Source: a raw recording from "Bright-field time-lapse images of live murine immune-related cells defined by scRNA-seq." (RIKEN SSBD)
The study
The depositors filmed single live mouse cells, then isolated them with an automated cell picker and profiled them by single-cell RNA sequencing, which gave each cell its type. One set covers three cell lines (T cell, leukemia, hematopoietic progenitor); the other covers primary blood CD4+ T, CD8+ T and B cells.

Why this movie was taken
It is one of many recordings pairing a cell's live images with its sequencing-defined type, and was not chosen for any event. This cell was assigned to the leukemia line; the three lines were imaged as a mixture (inferred from the file name). Greyscale bright field, one focal plane, Nikon Ti2-E, 20x objective; no marker, so brightness is optical contrast and depends on focus. 30 frames, 1 min apart, 0 to 29 min. The field is a 32 x 32 µm crop, apparently re-centred on the cell in each frame (inferred), so travel across the dish cannot be read. Frames were enlarged 4x from 100 x 100 px (0.08 µm per pixel as shown), with one fixed contrast; none dropped or averaged. No treatment is recorded; medium, temperature and substrate are unknown.

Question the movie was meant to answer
What do the outline, shape and internal texture of this cell look like over 29 min, and do they change?

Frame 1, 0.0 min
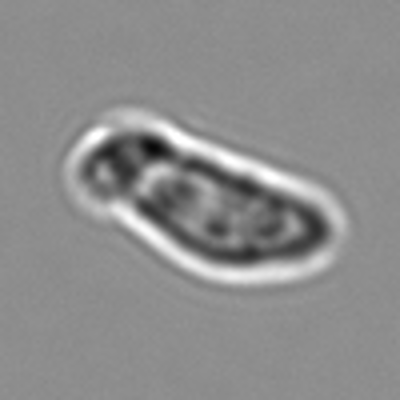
This is a single living mouse leukemia-line cell, one of a blood-cell family that normally grows loosely attached or in suspension. In such cells, a thin actin-myosin cortex under the membrane sets the shape. When the cortex relaxes evenly the cell rounds up. When actin assembly pushes at one end and myosin contracts at the other, the cell elongates and can crawl in an amoeboid way. The recording asks how stable that shape and the internal texture are over half an hour, so that they can be set beside the cell's transcriptome.

At the start the cell is strongly polarized rather than round, about 20 µm long and 8 µm wide, with a smooth, continuous edge that suggests an intact membrane. A shallow waist sets off a compact, dense knob at one end from the longer main body. The knob could be a contracted rear (uropod) or a protrusion; one frame cannot say which end leads. The body holds a paler region with several dark spots, probably the nucleus with nucleoli or dense chromatin, though vesicles and organelles above or below the focal plane could look similar. I see no cleavage furrow with two matched daughters, and no blebbing or fragmentation that would suggest death.

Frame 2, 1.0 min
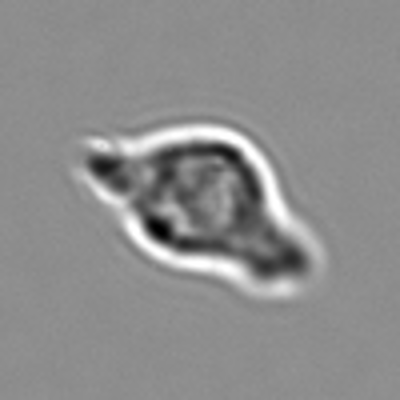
Within a minute the cell has redistributed its contents, gathering them into a rounded central body about 9-10 µm across with a narrow extension at each end. Tip-to-tip length stays near 20 µm, so the middle widened while both ends thinned. That speed suits actin-myosin remodelling of the cortex and is far too fast for growth. Probably the cortex tightened around the ends and pushed cytoplasm inward; alternatively, both tips may be holding the substrate while the body rounds up between them. A roll of the cell about its long axis could add to the apparent widening.

The paler, mottled zone is now compact and central, consistent with the nucleus rounding as squeezing eases, though the texture is also focus-dependent. A very dark spot now lies at the body's edge near the more pointed extension, possibly an organelle cluster or a membrane fold. With both ends narrow, the earlier idea of a single uropod weakens, and the front remains unclear. The outline stays continuous, without blebs.

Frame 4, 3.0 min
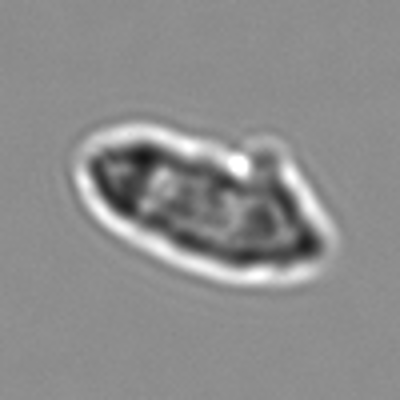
The cell is rebuilding its surface minute by minute, pushing out rounded protrusions and taking them back. At 2 min the pointed end had become a dense ball about 3 µm wide on a narrow neck. By 3 min the ball is gone and that end is broad and blunt, so cytoplasm probably flowed into it, or it retracted as the cell stretched. A smaller, paler knob now sits on the flank near the opposite end, close to where the edge was broken and granular at 2 min.

The pale knob looks bleb-like: in other amoeboid cells, cortical tension drives cytoplasm out where the membrane separates from the cortex, and re-formed actin and myosin then restrain or retract the bulge (PMC9337749). The ball was darker than the rest of the cell, so it looks more like a tightly contracted, densely filled end than a clear bleb, although a small sphere lying out of focus can also look dark. An actin-filled protrusion or a roll of the cell could look similar. Such quick reversal, with the cell remaining whole, argues against fragmentation.

The central mottled zone, probably including the nucleus, lengthens with the body, now about 20 µm by 8 µm. The very dark spot from 1 min did not persist, which weakens the organelle-cluster reading.

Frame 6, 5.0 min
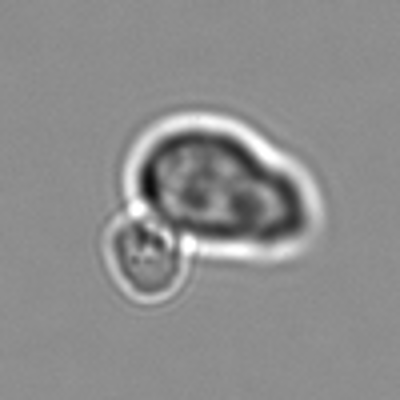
The cell retracts one protrusion and then throws out a much larger one, probably by squeezing fluid cytoplasm through a weak patch of cortex. By 4 min the flank knob has gone and a thin, pale margin borders the opposite blunt end. By 5 min a rounded bulge about 5-6 µm across has appeared near that end, while the main body has shortened from about 20 µm at 3 min to 14-15 µm.

The bulge's thin outline and pale interior fit a bleb with little dense content, like the pale flank knob before it. The body's projected area fell by about an eighth in the same minute, from roughly 103 to 90 µm², as if its cytoplasm had moved into the bulge, which covers about 22 µm². Dark granules cluster near its neck, perhaps organelles following the flow, and the curved boundary there could be leftover cortex. Actin-driven growth is possible. A small cell or particle drifting into contact is less likely, because the body should not shrink, but cannot be excluded.

The mottled zone, probably including the nucleus, stays in the main body, and the bulge is unlike a matched daughter, so division is unlikely. Its softer texture may partly reflect focus.

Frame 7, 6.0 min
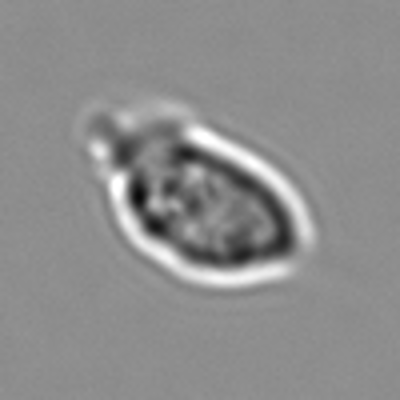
The cell has lost its large bulge within a minute and now protrudes at the adjoining end of the body, probably because one bleb was drawn back as the cortex gave way nearby. The body is again a smooth oval, about 17 µm by 9 µm. At the active end the sharp edge gives way to a thin, pale cap and a small knob about 2 µm wide. That could be a weak patch of cortex, although part of this end may simply lie out of focus.

Dark and bright granules like those at the bulge's neck now sit inside the body near this end, and the body has regained its projected area, consistent with cytoplasm and organelles returning as the bleb emptied. The cell may instead have rolled, leaving the bulge above or below the body. A small neighbour that touched and left is less likely, since none lies anywhere in the crop a minute before or after.

A very faint streak now leaves the opposite, smooth end, possibly a retraction fibre. If the body kept its orientation, protrusion is favouring one end while the other stays smooth, a hint of polarity. The mottled interior no longer shows a clear nuclear boundary.

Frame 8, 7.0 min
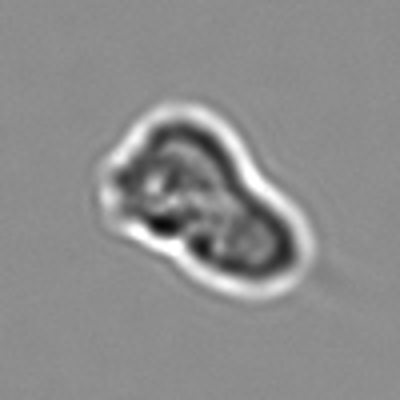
The cell is turning its active end into a broad lobe, probably as cytoplasm fills the space behind the thin cap while new cortex firms up the edge. Where the cap and knob stood at 6 min, a rounded shoulder now has a continuous, sharp outline. A small patch of that end stays uneven, so local protrusion may continue there.

Behind the lobe, both flanks have drawn in to a waist, leaving a smooth, narrower lobe at the opposite end. Actomyosin tightening could make this waist and push contents toward the active end, as in other amoeboid cells; bending or rolling could also contribute. The lobes are unequal and no mitotic figure is visible, so division remains unlikely.

Bright and dark granules still lie mostly toward the active end, which strengthens the hint of polarity. The streak from the smooth end is stronger than at 6 min and clearly above background, though it can be followed for only about 4 µm. It fits a retraction fibre marking the rear.

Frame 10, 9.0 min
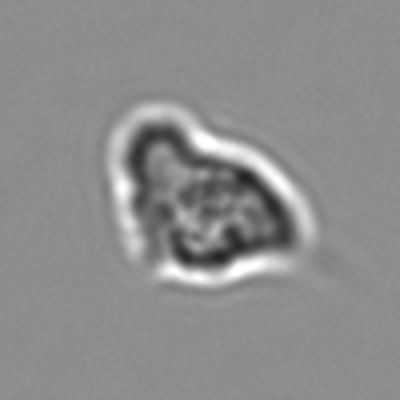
The cell keeps protruding from the same end but changes where on that end it pushes, probably as the cortex weakens at one site after another. At 8 min the waist had relaxed into an oval body, tipped by a pointed cap about 4 µm long. A curved dark boundary between them could be old cortex left behind as the membrane lifted, though overlap of the cap and body could look similar. By 9 min a rounded, smooth-edged lobe about 5 µm wide stands at one corner, and a thin, poorly defined margin borders the other. The lobe's clear interior fits fluid filling ahead of organelles, by blebbing or actin-driven growth.

The granules contradict my earlier hint: at 8 min most lay toward the opposite, tapered end, behind a paler round zone that may be the nucleus, so they are a poor guide to polarity. Repeated protrusion at one end is better evidence. The faint streak beside the tapered tip is visible again, modestly supporting a retraction fibre at the rear.

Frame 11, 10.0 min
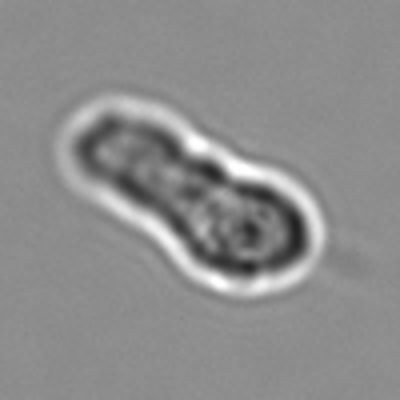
The cell stretches out along one axis, lengthening from about 16 to nearly 21 µm in a minute, as its active end becomes a broad, blunt lobe about 6 µm wide. Both the narrower lobe and the poorly defined margin seen at 9 min have given way to this one front with a continuous edge, probably as cytoplasm poured in and new cortex formed beneath the membrane. The body behind has narrowed, with a waist about 5 µm wide and a dark notch on one flank, so actomyosin squeezing could be driving contents forward, though actin-driven extension or a roll could contribute.

The new lobe is pale and sparsely granular, while a rounded zone with one prominent dark spot sits in the opposite lobe, probably the nucleus and a nucleolus. That reading fits interphase, despite the dumbbell outline.

The faint streak still trails from the nucleus-containing end, opposite the advancing lobe. This strengthens the front–rear assignment and the retraction-fibre reading, though actual crawling cannot be measured here.

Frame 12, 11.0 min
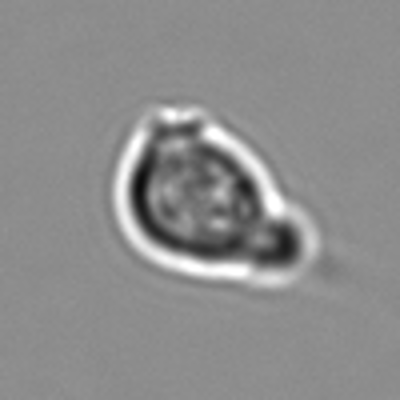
The cell draws itself together, shortening from about 21 to 15-16 µm. The waist between its two lobes gives way to one broad body about 10 µm across, with a dense knob about 4 µm wide on the streak side. The large lobe that held the probable nucleus at 10 min has shrunk to this knob, and mottled contents now fill the main body. Contraction of the rear cortex probably squeezed the nucleus and cytoplasm through the waist, leaving a uropod-like tail. Migrating leukocytes often empty their rear this way. The faint streak beside the knob fits a rear attachment.

Because the crop follows the cell, I cannot tell whether the rear advanced or the front lobe drew back; a roll could also contribute. The prominent dark spot is no longer distinct, so the nucleus's route is a guess.

At one corner of the opposite end, a dark band lies beneath a flat, uneven cap about 4 µm wide, possibly cortex under a new bleb. The edge elsewhere is smooth, and the cell looks intact.

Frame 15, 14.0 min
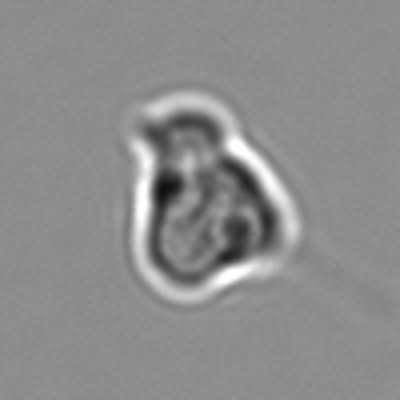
The cell keeps pushing from the capped corner, apparently alternating clear protrusions with refilling by granular cytoplasm. By 12 min the cap had become a pale process about 7 µm long, supporting the earlier idea of a developing protrusion; its straight sides and pointed tip suggest actin support rather than a simple round bleb. By 13 min granules reached into this corner of a compact, triangular body, so cytoplasm probably flowed in as the tip drew back, though rolling could contribute. Now a rounded lobe about 6 µm wide bulges there, with a dark spot at its neck that may be a cortical fold or organelles.

The rear knob had refilled to a broad taper by 12 min, so emptying of the rear is quickly reversible. The streak still leaves that corner in the same direction and has lengthened from about 4 µm at 9-10 min to at least 8 µm, reaching the edge of the crop. That fits a retraction fibre drawn out behind an attached rear. Protrusion points roughly away from it, so the front-rear axis holds. Near the streak-bearing corner, a pale arc about 3 µm across partly rings a dark spot, probably an internal body such as a vacuole. A smooth pale oval in the third lobe may be the nucleus.

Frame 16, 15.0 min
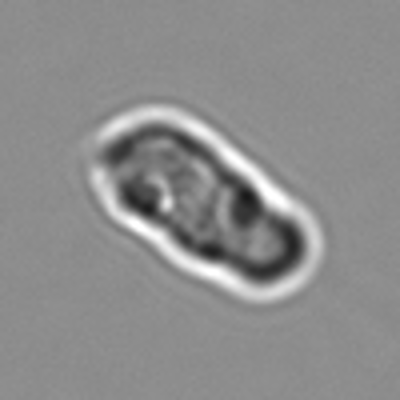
The cell pulls its three-lobed outline back onto one axis, probably because cortical contraction draws in the side lobes and pushes their contents toward the two ends. It stretches from about 15 to 18-19 µm while its widest part narrows from roughly 12 to 8 µm, so this is redistribution rather than growth; rolling could also contribute.

The tapered corner that carried the streak is now a blunt, smooth lobe about 6 µm wide with a pale interior, suggesting that cytoplasm entered it. The streak is barely traceable but keeps its direction, so this is probably the same corner; the retraction fibre may have thinned or detached, or left focus. The supposed rear can therefore swell as well as narrow, without protruding: its edge is smooth. The opposite end keeps a small break in its sharp edge, so its cortex may still be remodelling and the front-rear axis is unchanged.

A dark spot with a pale arc on one side lies at the rear lobe's shallow neck, probably the partly ringed body of 14 min. The smooth oval I called a possible nucleus at 14 min is no longer distinct; the mottled zone in the larger lobe is now the better candidate.

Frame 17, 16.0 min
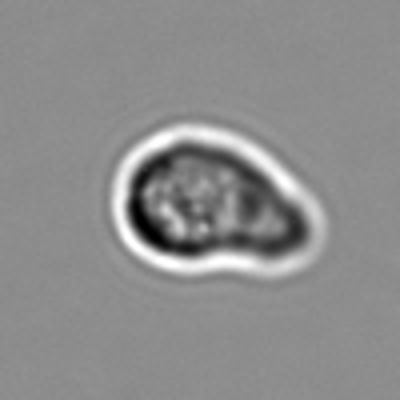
The cell draws in and rounds its larger lobe, shortening from about 18-19 to 15 µm while its broadest part widens to 9-10 µm, probably because cortical tension pulled back the ends and returned cytoplasm to the middle. The small break in the far end's edge has closed into a smooth, continuous contour with no new cap. This fits cortex re-forming there, and so a brief pause in protrusion, although a shift in focus could also sharpen that edge.

The other lobe narrows to a blunt taper, with an indentation left on only one flank and a fainter dark spot at its neck. Some of its contents therefore probably flowed back, so the swelling seen at 15 min was temporary. The streak is no longer clearly traceable; the fibre may have let go or faded.

Fine bright and dark granules now crowd the larger lobe, probably as organelles were packed together, and hide any clear nuclear outline. The dark spot has kept its place near the taper since 14 min, and its earlier pale arc favours an internal body over a cortical fold or a passing focus effect.

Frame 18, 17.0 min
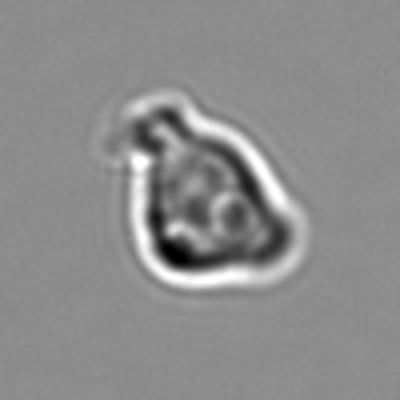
The cell ends its brief pause by pushing a new process out of the larger lobe, whose edge was smooth a minute ago. The body becomes pear-shaped as a neck about 5 µm wide extends roughly 4 µm from one corner, with a faint, ragged veil at its tip. A pale channel runs from the body into the neck, so cytoplasm is probably being squeezed through a weak patch of cortex. The irregular tip fits a thin actin-rich sheet better than a round bleb, although part of it may lie out of focus. The opposite side is broad and smooth, consistent with protrusion again favouring one end, though rolling could have relocated these corners.

The fine granules give way to a few larger dark spots. One, near the blunt lobe, now has a nearly complete pale rim about 3-4 µm across. It lies where the partly ringed spot has been since 14 min, so it is probably the same internal body, such as a vacuole or nucleolus, seen in better focus.

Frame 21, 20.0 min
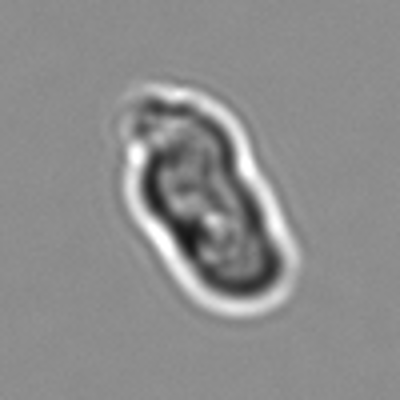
The cell inflates its new process, takes it back and then stretches onto a single axis, probably as cortical contraction drives cytoplasm in and out of one active end. By 18 min the neck had swollen into a smooth, pale, rounded lobe about 6 µm wide, which fits bleb-like filling behind the veil seen at 17 min. By 19 min both this lobe and the blunt side lobe were absorbed into a stout body, with ragged edges and small dark dots at the active end. Round lobes and ragged sheets thus alternate at one site, so bleb filling and actin assembly may both work there. Now the cell is about 18 µm long and 8 µm wide, smooth and rounded at the opposite end, while one active corner stays uneven, consistent with continued cortical remodelling or partial defocus.

The ringed dark spot persisted in the non-protruding part through 19 min, strengthening the internal-body reading, possibly a vacuole. It is no longer distinct, perhaps because it moved out of focus as the cell narrowed or rolled.

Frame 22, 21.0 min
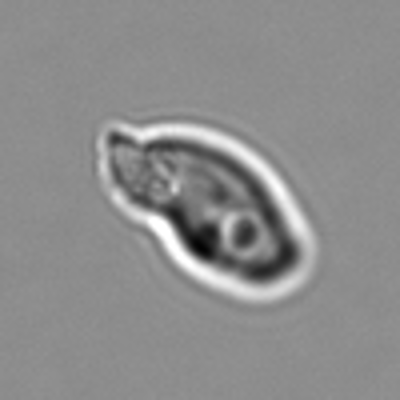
The cell turns its uneven active end into a distinct process about 4 µm long and 5-6 µm wide, probably as cytoplasm moves through the remodelling corner and cortex re-forms around it. A notch on one flank and a waist on the other set it off, while total length stays near 18 µm, so this is redistribution, not growth. Unlike earlier clear lobes, the process is finely granular and has an angular tip. That fits organelles entering early, or an actin-supported, flattened extension, more than a fresh, fluid-filled bleb. Brighter granules gather at its neck.

The ringed dark spot is sharp again, about 3-4 µm across, in the smooth opposite end. If it is the same body, its disappearance at 20 min was probably a focus or rolling effect, which strengthens the internal-body reading. A vacuole remains plausible, but a nucleolus with a pale surround or an engulfed particle cannot be excluded. Protrusion again favours the end away from it, a modest sign of polarity.

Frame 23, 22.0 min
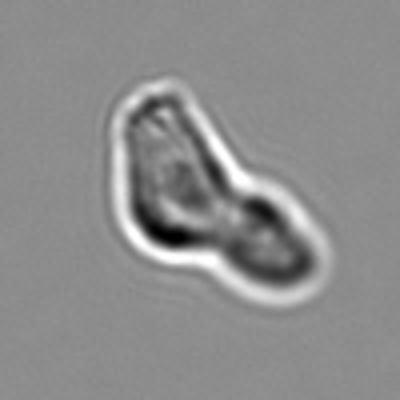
The cell squeezes its middle and shifts most of its contents toward the active end, probably as a band of actomyosin tightens and drives cytoplasm forward. The angular process and its notch have merged into a blunt-ended lobe about 12 µm long and up to 8 µm wide, while a waist about 5 µm wide now pinches both flanks and leaves a smooth rear lobe about 6 µm wide. End-to-end length changes little and the body bends at the waist, so bending or rolling could contribute to the outline.

Short dark and bright streaks remain just behind the blunt tip, consistent with membrane folds or organelles in a still-remodelling front. A mottled patch bordered by a pale arc lies in the larger lobe, possibly the nucleus, but no clear envelope is visible. The ringed body is no longer distinct in the rear lobe; it may have moved forward or left focus. The unequal, irregular lobes again resemble the 10 min dumbbell more than division.

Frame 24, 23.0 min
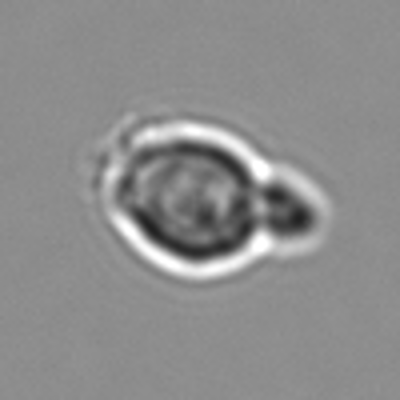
The cell empties its rear lobe into the main body, probably as actomyosin tightens around the rear and waist and drives cytoplasm forward. The rear shrinks from about 6 µm wide to a dense knob about 4 µm across on a neck about 3 µm wide, while the front lobe rounds into a body about 11 µm by 10 µm and the whole cell shortens from 19-20 to about 16 µm. The same dumbbell-to-knob sequence occurred at 10-11 min, with the knob at the same end of the cell, so the uropod-like reading regains some support, though that earlier knob soon merged back and rolling could contribute.

Opposite the knob, a faint, ragged fringe about 2 µm deep now lies outside the rounded edge. It fits a thin actin-rich sheet or ruffle better than a round bleb, but could be membrane left as the blunt front drew back.

A rounded, mottled zone with a dark spot fills the body's centre, probably the nucleus with a nucleolus, less squeezed than before. The unequal knob still argues against division.

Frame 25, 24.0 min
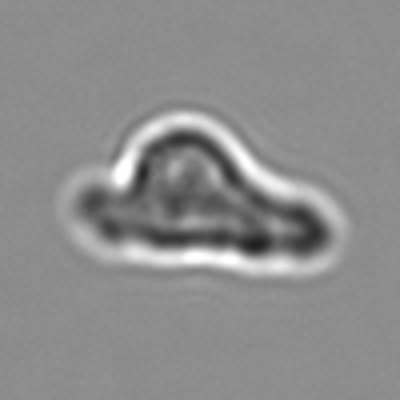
The cell stretches out again, lengthening from about 16 to 21 µm as both ends extend and its rounded body becomes a dome between them. Where the ragged fringe lay, a blunt process about 4 µm wide now has a continuous edge. This suggests the fringe was a site of active protrusion that cytoplasm has since entered, rather than membrane left by a retreating front. At the opposite end, the neck has opened from about 3 to 4 µm, and the former dense knob, no wider than before, now runs smoothly into the body. The constriction was therefore temporary, although the narrow, smooth end keeps its place opposite the protruding side.

One flank is now nearly straight from end to end, probably because the cortex is taut between the two processes, or because both tips are holding the substrate. The mottled zone in the dome is probably the bulky nucleus, displaced toward the other flank, though no envelope is clear. Rolling or bending could also give this lopsided outline. The intact edge and unequal lobes still argue against fragmentation or division.

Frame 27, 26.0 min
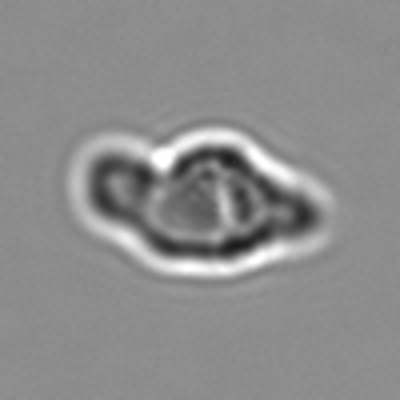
The cell contracts at both ends, then pushes out again from the side where its edge had loosened. By 25 min it had shortened from about 21 to 16-17 µm, leaving a dense knob about 3 µm wide at one end and a ragged, faint margin along the shoulder by the other. That shoulder has now become a rounded lobe about 5 µm wide with a continuous edge and a sharp notch at its neck. Cytoplasm probably filled a weakened patch before new cortex formed, although part of the margin may have been out of focus. The knob has broadened into a short taper, so its pinched shape is again temporary, but the same end has now narrowed and refilled repeatedly while protrusion stays on the other side, as expected of a rear.

A pale boundary now encloses a smooth oval zone, probably the nucleus, with a pale bar separating off a narrow dark body. This could be a nuclear fold, or the earlier ringed body pressed against the nucleus. A metaphase plate is less likely in such an unrounded cell. Rolling may have exposed this view.

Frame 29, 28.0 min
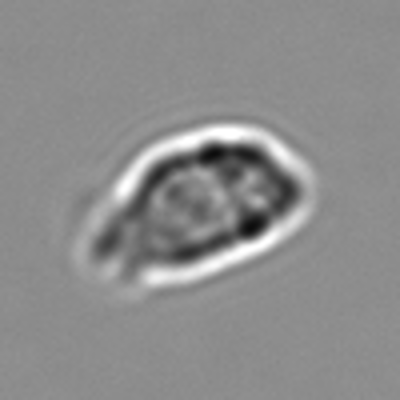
The cell absorbs its last lobe and keeps moving the site where its surface loosens, probably as cortex re-forms at one spot and weakens at another. By 27 min the 5 µm lobe had merged into a compact body about 15 µm long, and a thin, flat cap about 2 µm deep stood outside a dark band on the dome-shaped flank. This resembles membrane lifting from the old cortex, although an actin sheet could look similar. Now the cell is an oval about 17 µm by 9 µm. That flank is smooth, and a faint, ragged margin lies at one end instead, opposite the end that had been narrow. The long axis has swung by only about 20°, too little to carry the cap from flank to end, so unless the cell also rolled, this is a new active patch.

A rounded zone about 6 µm across, with a pale rim and dark spots, is probably the nucleus with nucleoli. The pale bar and narrow dark body were lost within a minute, which argues further against a metaphase plate and favours a transient fold or changed view. Two dark patches now face each other across the body, but the outline shows no furrow there.

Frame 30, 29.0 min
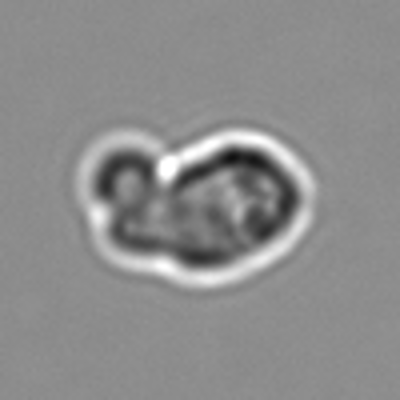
The cell ends the recording by turning its loosened end into new protrusions, probably as cytoplasm enters the weak patch and cortex re-forms around it. Where the ragged margin lay at 28 min, a rounded lobe about 5 µm wide now stands beside a smaller, blunt one. Both have continuous edges, and a sharp notch on one flank marks the larger lobe's neck. Its smooth, pale interior fits a bleb, though actin could support it and rolling or refocusing could contribute.

The opposite end stays smooth. There a dark spot is partly bordered by a pale arc, possibly the earlier ringed body, but its identity is unresolved. The probable nucleus has lost its clear rim. The two facing dark patches no longer stand out as a pair and no furrow formed between them, further weakening division.

Over 29 min, the cell repeatedly remodelled its outline and visible texture without visible fragmentation. Individual lobes lasted a minute or two, but from 4 min nearly all rose on the side away from one smooth, often narrow end, so the front-rear axis outlasted the protrusions. Migration could not be measured.

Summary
This mouse leukemia-line cell behaves like a small, pressurised, restless amoeboid cell. Its cortex probably contracts, cytoplasm fills weak patches, and new cortex then firms up or retracts each bulge; no marker shows actin, myosin or flow directly. It began elongated, about 20 by 8 µm (0 min). A bulge 5-6 µm across appeared at 5 min, as the body's projected area fell by about an eighth, and was gone at 6 min. The active end broadened at 7 min and the cell stretched into a dumbbell at 10 min, then shortened to a body with a dense knob at 11 min. Side lobes came and went (12-14 min) before it returned to one axis (15 min) and paused briefly (16 min). A similar waist-to-knob sequence followed at 22-23 min at the same end, and the neck reopened by 24 min. Loosened margins became lobes at 25-26 and 28-29 min. The cell never visibly fragmented and no division furrow formed. Length varied between about 15 and 21 µm without a sustained trend, so this is redistribution, not growth.

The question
The movie answers the question clearly for outline, partly for internal texture. The outline is usually elongated or lobed, with mostly smooth edges and one or more uneven sites, and it changes within a minute: compare 0, 7, 15, 22 and 29 min, and the 5-6 and 10-11 min steps. Blebs grow within tens of seconds in other cells (PMC9337749), so some may have come and gone between frames. The interior is mottled, with granules, pale zones and dark spots that rearrange throughout. The probable nucleus is clearest at 26 and 28 min, but never certain. One focal plane cannot separate organelle movement from rolling or refocusing. The movie cannot show migration, because the crop follows the cell. Three other leukemia-line recordings show similar restless protrusion opposite a smoother or knobbed end, whereas one progenitor-line cell rounded up and stayed largely round; so few cells cannot define either line.

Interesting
1. From 4 min, protrusions and loosened margins nearly all arose on the side away from one smooth, often narrow end, which pinched to a knob at 11, 23 and 25 min; the 27 min cap, on a flank, was the main exception. The axis turned only slowly, near the end. This looks like a persistent front and a uropod-like rear, as in migrating leukocytes (PMC2808253), with short-lived protrusions. Confidence is fairly high for the bias, low for its cause. Uncropped tracking with actin and myosin reporters, plus myosin inhibition, could test it.

2. A dark spot with a pale rim, about 3 µm across, was partly ringed at 14-15 min and clear at 17-19 and 21 min, in the non-protruding part; a similar one at 29 min may be the same. Another leukemia-line cell carries a smaller ringed spot that changes place. It could be a vacuole, nucleolus or engulfed particle. Confidence is moderate that it is internal, low for identity. Focus stacks with DNA, nucleolar and lysosome dyes would help.

3. A faint streak left the smooth end from 6 to 15 min, except at 8 min, always in nearly the same direction. It lengthened from about 4 µm to at least 8 µm by 14 min, then was lost. This fits a retraction fibre, meaning temporary adhesion in a normally loosely attached cell type, better than chance debris; another leukemia-line cell trails a similar streak opposite its ragged front. Confidence is moderate. Membrane dye with interference reflection microscopy, on adhesive and non-adhesive substrates, could decide.

